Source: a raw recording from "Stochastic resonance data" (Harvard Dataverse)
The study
The authors patch-clamp single cells isolated from the rabbit sinoatrial node, the heart's pacemaker, inject noise or sine-wave currents of different amplitudes, and examine the role of stochastic resonance (an effect of noise on the response to weak signals).

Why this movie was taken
It is one of forty calcium recordings made during perforated-patch current clamp. Noise amplitude varies between recordings, and the first 10 s of each serve as its own baseline. Some may be repeat trials on one cell. Left: calcium indicator fluorescence (dye not recorded), grey, fixed contrast. Right: the same field as smoothed dF/F, black 0 to white 0.95, relative values only; movement or focus shifts also show here. The recording is 600 frames, 50 ms each, 0-30 s, each averaging 5 camera frames, binned 3x3. Frame rate is inferred. No stimulus in frames 1-200; 25 pA white-noise current through the pipette in frames 201-400 (10-20 s); none in frames 401-600. No drug is listed. Voltage is not shown and pixel size is unknown. Other cells or debris may be in view; straight horizontal steps or fine grids are probably camera artefacts.

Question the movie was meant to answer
Does the cell's calcium activity differ before, during and after the injected noise, and if so, in timing, size or location?

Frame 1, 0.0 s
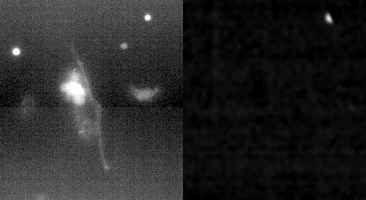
The thin, spindle-like cell running diagonally through the field is probably the sinoatrial node myocyte under study. Pacemaker cells normally depolarise themselves between beats: the funny current, calcium channels, and sodium-calcium exchange fed by local calcium release from ryanodine receptors push the membrane to threshold. L-type channels then open, calcium release spreads through the cell, and SERCA and the exchanger clear it before the next beat. Isolated node cells do not all beat. Some stay silent or produce only local releases, and these may sit close enough to threshold for small, random currents to matter. The experiment tests this by injecting 25 pA noise through a perforated patch, from 10 to 20 s.

At this baseline instant the cell is in a low-calcium state, with no wave, spark or whole-cell transient: dF/F is near zero along its length. One frame cannot separate true dormancy from a pause between beats. The intensely fluorescent mass against its flank also shows no dF/F signal, so its brightness is steady; it could be dye-loaded debris, a damaged neighbour or a thick part of this cell. The only dF/F signal lies at a small round particle away from the cell, and its half-bright, half-dark shape suggests displacement, not calcium release.

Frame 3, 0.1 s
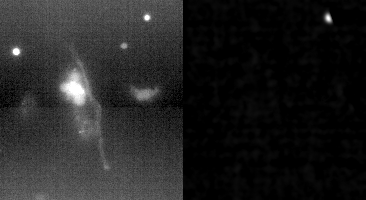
The myocyte stays in its low-calcium state over this 0.1 s: neither the thin process nor the broader region beside it shows dF/F above the faint flicker seen across the empty background. The cell is therefore neither starting a detectable transient nor visibly relaxing from one. SERCA and sodium-calcium exchange are probably balancing any small leak from the store, though releases that are weak, brief or out of focus could be lost in this smoothed signal.

The interval is still too short to call the cell dormant. Beating rabbit node cells typically cycle every few hundred milliseconds, so a diastolic pause could look the same. The flank mass also remains steady. The small round particle shifts slightly while keeping its one-sided dF/F signal, which strengthens the reading that it is drifting rather than releasing calcium.

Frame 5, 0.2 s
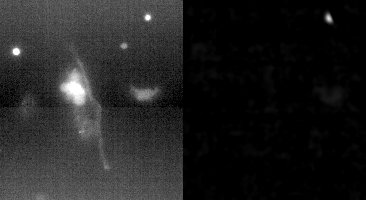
The crescent-shaped body beside the spindle-like myocyte may be starting a small calcium rise, while the myocyte itself stays in its low-calcium state. A faint dF/F signal appears first on the crescent's far side, then covers most of its outline by 0.2 s. It matches the crescent's shape and lasts through successive frames, unlike the scattered background flicker.

If the crescent is a living cell, calcium is probably entering through its channels or leaving its stores. The apparent spread could mean a release wave, but a signal this weak may simply cross the detection limit unevenly, and a slight focus change could also brighten it. No noise current is flowing yet, so any activity here is spontaneous.

The myocyte's process shows only a trace at flicker level, so it shares no clear transient with the crescent. My earlier assumption that the spindle is the patched cell is now less secure, because the crescent could be the recorded cell.

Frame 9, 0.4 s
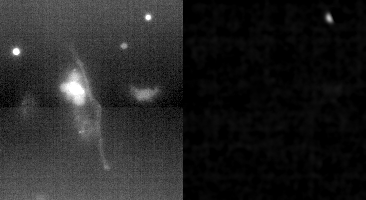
The crescent-shaped body does not go on to a full calcium transient. Its faint dF/F signal persists briefly after 0.2 s, fades almost into the background by about 0.3 s, returns weakly and mostly along its outline, then is nearly gone by 0.4 s. A whole-cell transient driven by L-type calcium entry and ryanodine-receptor release would normally climb well clear of the noise, then decay smoothly as SERCA and sodium-calcium exchange remove calcium. This waxing and waning is therefore probably weak local calcium release that never recruits the whole body. It stands above the flicker of the empty field, and the crescent's outline stays still, so movement explains it less well; a small focus change cannot be excluded for a signal this weak.

The spindle-like myocyte shows no wave, local release or transient above background. It has now stayed quiet for about 0.4 s without injected current, long enough to make fast beating less likely but not slow or irregular beating.

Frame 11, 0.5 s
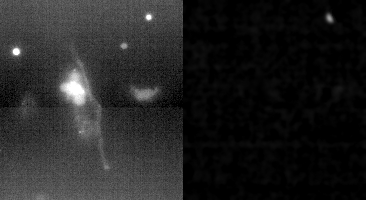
The myocyte stays quiet through 0.5 s: no release site or wave appears along its process or in the broader region beside it, and the faint patch near the bright flank mass is no stronger than flicker over empty background. The membrane has therefore probably not fired an action potential in this interval, since L-type entry and the ryanodine-receptor release it triggers would normally raise calcium along the whole cell. Small local releases could still be lost in the noise, and without voltage, slow diastolic depolarisation towards threshold would go unseen.

The crescent-shaped body again shows weak traces, mainly near one tip and edge, without any visible displacement. They fit further small local releases, though each one alone is too faint to prove it.

One correction: I called the myocyte "low-calcium", but relative dF/F shows only that calcium is near its own baseline; a steadily raised level would look the same.

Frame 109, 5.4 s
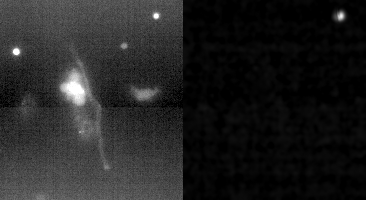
The crescent-shaped body is producing repeated small, local calcium releases before any noise is injected, so it is probably a living cell or cell fragment. Compact patches have brightened and faded in it about once a second since the recording began, most often near the tip facing the myocyte. The latest starts as a weak signal near its middle and far side at about 5.0 s, gives way to a patch nearer the myocyte that is strongest at 5.1-5.2 s, and is gone by 5.4 s. The patches lie inside an outline that does not move, and nothing beside them dims in exchange, which fits calcium leaving clusters of ryanodine receptors and then being cleared better than drift does. The shift could be a short wavelet or two sites firing in turn, and it never fills the crescent, so this does not look like an action-potential transient.

The crescent is again a candidate for the recorded cell. The spindle-like myocyte has shown no transient at any point up to 5.4 s. The small particle has visibly moved, confirming that its signal comes from displacement.

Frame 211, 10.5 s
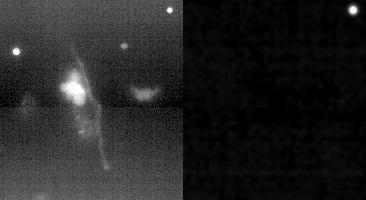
The myocyte makes a very small calcium rise along its whole visible length about 0.1 s after the noise begins, without going on to beat. At about 10.1 s a faint dF/F trace follows both limbs and the bend together, with no starting point or travelling front, and it is gone by 10.2 s. It is the largest cell-wide change so far, roughly ten times the frame-to-frame scatter of the 10 s baseline, in which the cell never fired. The crescent-shaped body does not brighten at that moment, so a shift in focus or illumination of the whole field is unlikely.

A brief depolarisation by the injected current could have opened a small fraction of the calcium channels throughout the membrane, too few to trigger full store release. That would produce a weak, even rise that is quickly buffered and cleared, and would fit this cell being the patched one. It is still a single event, so its timing alone cannot prove that the current caused it.

For the rest of the first half second of noise the myocyte shows no sustained response, so its membrane has probably not reached threshold.

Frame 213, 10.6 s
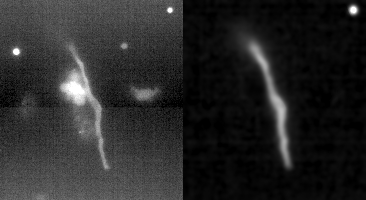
The spindle-like myocyte fires a whole-cell calcium transient about 0.6 s into the injected noise, almost certainly triggered by an action potential. Calcium rises along its whole visible length at once, from baseline to about half the current level in one step and higher in the next, with no starting site or travelling front. A ryanodine-receptor wave spreading by diffusion, typically around 100 µm/s in cardiac cells, would probably cross a cell this long more slowly. More likely, depolarisation opened L-type channels throughout the membrane and their calcium entry triggered store release everywhere.

The crescent-shaped body, the flank mass and the granular region below it stay at baseline, which rules out an illumination change and supports the spindle as the patched cell. The flank mass is therefore probably not part of this cell, as I had allowed.

Noise may have pushed the membrane over threshold: this is the cell's first beat, and none occurred in the 10 s before the current was switched on. One transient still cannot exclude a spontaneous beat.

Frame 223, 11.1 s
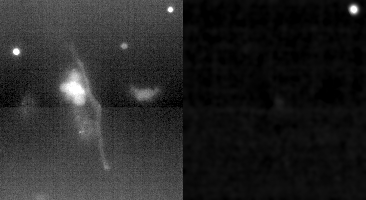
The myocyte completes its transient and returns close to baseline by 11.1 s, consistent with an action potential ending and calcium being cleared. Calcium stays high along the whole cell, sagging slightly, until about 10.75 s, drops to less than half its peak by 10.8 s and about a seventh by 10.9 s, and is nearly gone by 11.0 s. The early plateau probably reflects calcium entry and release continuing during depolarisation, although slow or near-saturated dye could flatten the peak. Once repolarisation closes the L-type channels, SERCA and sodium-calcium exchange can outpace the remaining release.

The thicker bend at mid-cell clears last, leaving a fading spot. It may house the nucleus, which lacks SERCA inside and loses calcium mainly through its pores; greater thickness or a late local release are alternatives.

No second transient follows by 11.1 s, although noise continues, so it is not driving rapid firing here.

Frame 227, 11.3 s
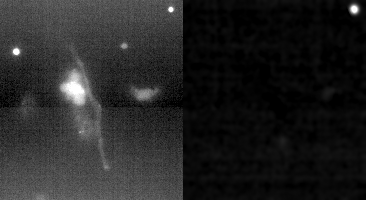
The myocyte probably makes a small local calcium release shortly after its beat, without firing again. The residual spot at the mid-cell bend fades by 11.2 s. A weak dF/F signal then appears in two patches on the limb beyond the bend, the stronger one nearer the tip. They merge into a short streak and are nearly gone by 11.3 s, leaving a faint spot between them. The other limb stays at baseline, so this is not a second action-potential transient. One or two ryanodine-receptor clusters may have opened, perhaps as a SERCA-refilled store recovered. In node cells, such releases can help depolarise the membrane through sodium-calcium exchange, but no beat follows here by 11.3 s.

The crescent also shows a weak local patch, passing from one side to its middle. It resembles the local releases seen there before the noise began, so its overlap with the myocyte's release is probably coincidence. The steady flank mass and confined patches make a field-wide cause unlikely. Neither event can be tied to the ongoing noise.

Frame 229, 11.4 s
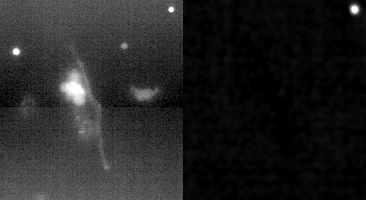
The myocyte's small local release dies out without recruiting the rest of the cell. The faint spot on the limb beyond the bend weakens over about 50 ms and is lost in background flicker by 11.4 s, without spreading along the limb or toward the bend. Diffusion, SERCA and sodium-calcium exchange probably dispersed and removed this small amount of calcium. Neighbouring ryanodine-receptor clusters may still have been recovering from the beat or have had too little store calcium to pass the release on, although the signal is weak enough that its end could also be noise.

About 0.8 s after the transient began, the cell has not fired again despite continuing noise current. Any inward exchanger current from this release was therefore not enough, even with the noise, to trigger a visible beat.

The crescent's patch also vanishes, within one frame. The crescent has released calcium in brief, confined patches since before the noise, so the shared ending needs no common cause and does not make the myocyte's release doubtful.

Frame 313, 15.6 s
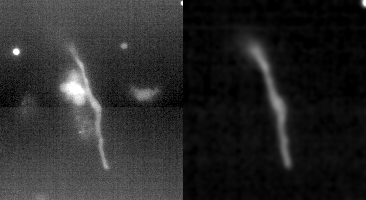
The myocyte has gone from one isolated beat to a steady rhythm while the noise is running. After the pause, calcium rises weakly along both limbs near 11.8 s and again near 12.0 s without a full transient, probably because subthreshold depolarisations opened only some calcium channels. The cell then fires at about 12.3 and 13.0 s and settles to a cycle of about 0.47 s. These beats fall during the noise, but spontaneous pacemaking could also produce them.

From the third beat on, each begins with a local calcium release on the limb below the bend. At 15.4 s it is a compact spot with the rest of the cell at its diastolic level. At 15.45 s calcium is high around the spot and weakly, evenly raised along the far limb; by 15.5 s it is high throughout. The even rise far from the site fits an action potential starting within that step better than a wave. Exchanger current from the release may have helped reach threshold, alongside the noise, but order alone does not prove it.

Between beats, fluorescence no longer falls to its level before the first beat; it stays higher by roughly a tenth of a transient, so calcium is probably cleared incompletely. The transients lack the first beat's plateau, lasting about 0.14 s at half height instead of 0.25 s, perhaps because the action potential is shorter. The bend again clears last, favouring a fixed feature such as the nucleus or greater thickness.

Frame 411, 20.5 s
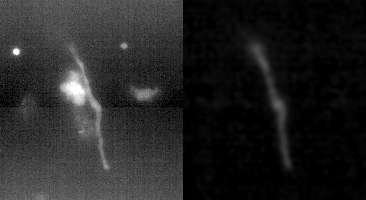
The myocyte keeps beating after the injected noise stops at 20.0 s, so this beat did not need ongoing current. It clears a transient by about 20.2 s and completes a cycle in roughly 0.5 s. The earlier noise may have started a rhythm that outlasts it, but spontaneous recovery could look the same.

A local release precedes the beat again, on the same limb as at 15.4 s, suggesting a recurrent cluster of excitable ryanodine receptors. The spot lengthens into a bright streak by the next step, probably a short wavelet recruiting neighbours. The other limb then goes from baseline to high calcium in one step, so an action potential probably took over; exchanger current from the wavelet may have helped trigger it without noise.

A faint ring appears at the bend during the wavelet. It could be calcium around a nucleus, whose interior lags, or slight contraction displacing the cell. Calcium peaks beside the bend at 20.4 s, then falls markedly by 20.5 s.

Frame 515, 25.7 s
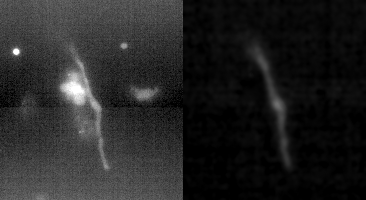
The myocyte is still beating more than 5 s after the noise ended, again at roughly 0.5 s per cycle, so its rhythm now looks self-sustained. Whether the noise started it remains open.

After the bend clears last, calcium sits at baseline at 25.4 s. A bright streak then appears on the limb below the bend, with a weaker patch near the opposite tip, and the next step brings high calcium along the whole cell. Recurrence on this limb supports a preferred release site that probably feeds exchanger current late in diastole. A second site would shorten the distance waves must cross, but an action potential still explains the near-simultaneous rise better.

The cell straightens at the bend as calcium peaks, then relaxes, so it probably contracts. Movement may therefore explain the ring, and part of the peak beside the bend that I attributed to calcium at 20.4 s.

The crescent brightens locally at 25.3 s, on the side nearer the myocyte, while its outline stays steady, which strengthens the case for independent local release there.

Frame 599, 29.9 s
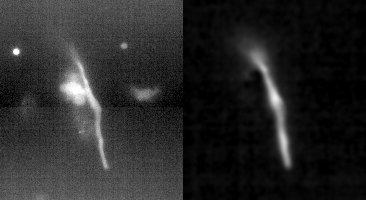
The myocyte is still beating nearly 10 s after the noise ended, now at about 0.53 s per cycle. The whole 10 s baseline was free of beats and firing has not stopped since 13 s, which fits noise starting a rhythm that then sustains itself, but the lack of voltage and of a trial without current leaves spontaneous onset possible.

Calcium clears to its diastolic level by 29.6 s, again last at the bend. A diffuse patch then appears near the far tip at 29.7 s, before a compact spot just below the bend at 29.75 s that lengthens into a strong streak by 29.8 s. The tip region also released in the 25.5 s cycle. The spot does not repeat that cycle's site: it lies clearly nearer the bend than the one used at 15.4, 20.3 and 25.5 s. Late-diastolic release therefore comes from several regions, and the leading one changes from beat to beat, as expected if clusters of ryanodine receptors recover and open partly at random. All could feed exchanger current. The weak rise along both limbs at 29.8 s may be the action potential's onset caught within the exposure. Calcium is high throughout one step later.

As calcium peaks, the bend straightens and the flank mass deforms beside a dark notch, suggesting that contraction tugs on attached material.

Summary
A sinoatrial node cell beats when the inward currents of diastole, including exchanger current fed by local store release, bring its membrane to threshold. L-type calcium entry then triggers ryanodine-receptor release throughout the cell, and SERCA and the exchanger clear the calcium.

This myocyte is silent for the whole 10 s baseline. About 0.1 s into the noise, calcium rises faintly along its entire length, and the first full transient follows at about 10.6 s. During the pause after it, the cell makes local releases and two more weak rises along both limbs, near 11.8 and 12.0 s, probably subthreshold. It fires again at about 12.3 and 13.0 s, then beats steadily, averaging 0.48 s per cycle during noise and 0.53 s afterwards, until the end. The near-simultaneous rise along both limbs implies action potentials, although voltage was not shown. The bend hardly moves in the first beat but straightens in later ones, so contraction grows as the rhythm settles.

The separate crescent-shaped body releases calcium locally at a similar rate before, during and after the noise, so it acts as an unstimulated neighbour.

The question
Yes, calcium activity differs clearly before and during noise, but the movie only partly explains why. Frames 1-200 contain no whole-cell transient; beating is regular from about 13 s. After the noise (frames 401-600) it persists. The slowing is gradual, with no clear step when the current stops.

Location changes from silence to weak cell-wide rises, then whole-cell transients preceded by local releases. In size, the first transient is the smallest and longest; later ones are about a third taller and fall by only a few percent after the noise, though movement affects these values. Fluorescence between beats stays above the silent level by roughly a tenth of a transient.

The onset fits noise triggering a self-sustaining rhythm. In another recording (575), a different quiet cell fired only once, during the noise, with its clearest weak calcium rises confined to that period. However, what appears to be this same cell, in recording 593, fired irregularly without any noise. Spontaneous onset therefore remains a real alternative. One trial also cannot demonstrate stochastic resonance, which would require a weak signal and several noise amplitudes.

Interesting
1. The rhythm outlasts the noise by 10 s. The cell may have two stable states, quiet and beating: brief subthreshold pulses are reported to switch beating node cells to dormancy (cited in PMC8063038). Early beats might sustain the second state by reloading stores, although dormant and firing guinea-pig cells had similar store content (cited in PMC8063038). The raised calcium between beats is another candidate. Persistence is certain; the mechanism is a guess. Repeat trials with sham injections, a single brief pulse and store-load measurements (caffeine) would test it.

2. Local release leads the regular beats. It starts most strongly on the limb below the bend in about 20 of 34, including the first eight, and in the rest near the bend or far tip. The limb may hold the most excitable ryanodine receptors, but the leading site varies. Rabbit node cells average about 13 such releases per cycle (PMC3695077). I am confident of the sites, less so of their role. Faster imaging with voltage, plus ryanodine or exchanger block, would test it.

3. The first transient lasts about 0.25 s at half height, later ones about 0.14 s. Shortening could reflect faster SERCA uptake or briefer action potentials as the rhythm settles. The difference is clear along the whole cell; its cause is uncertain. Voltage with a ratiometric dye, with contraction blocked, would separate these. CaMKII inhibition is a possible further test, but it can itself stop firing (PMC11719954), so the cell would need pacing.

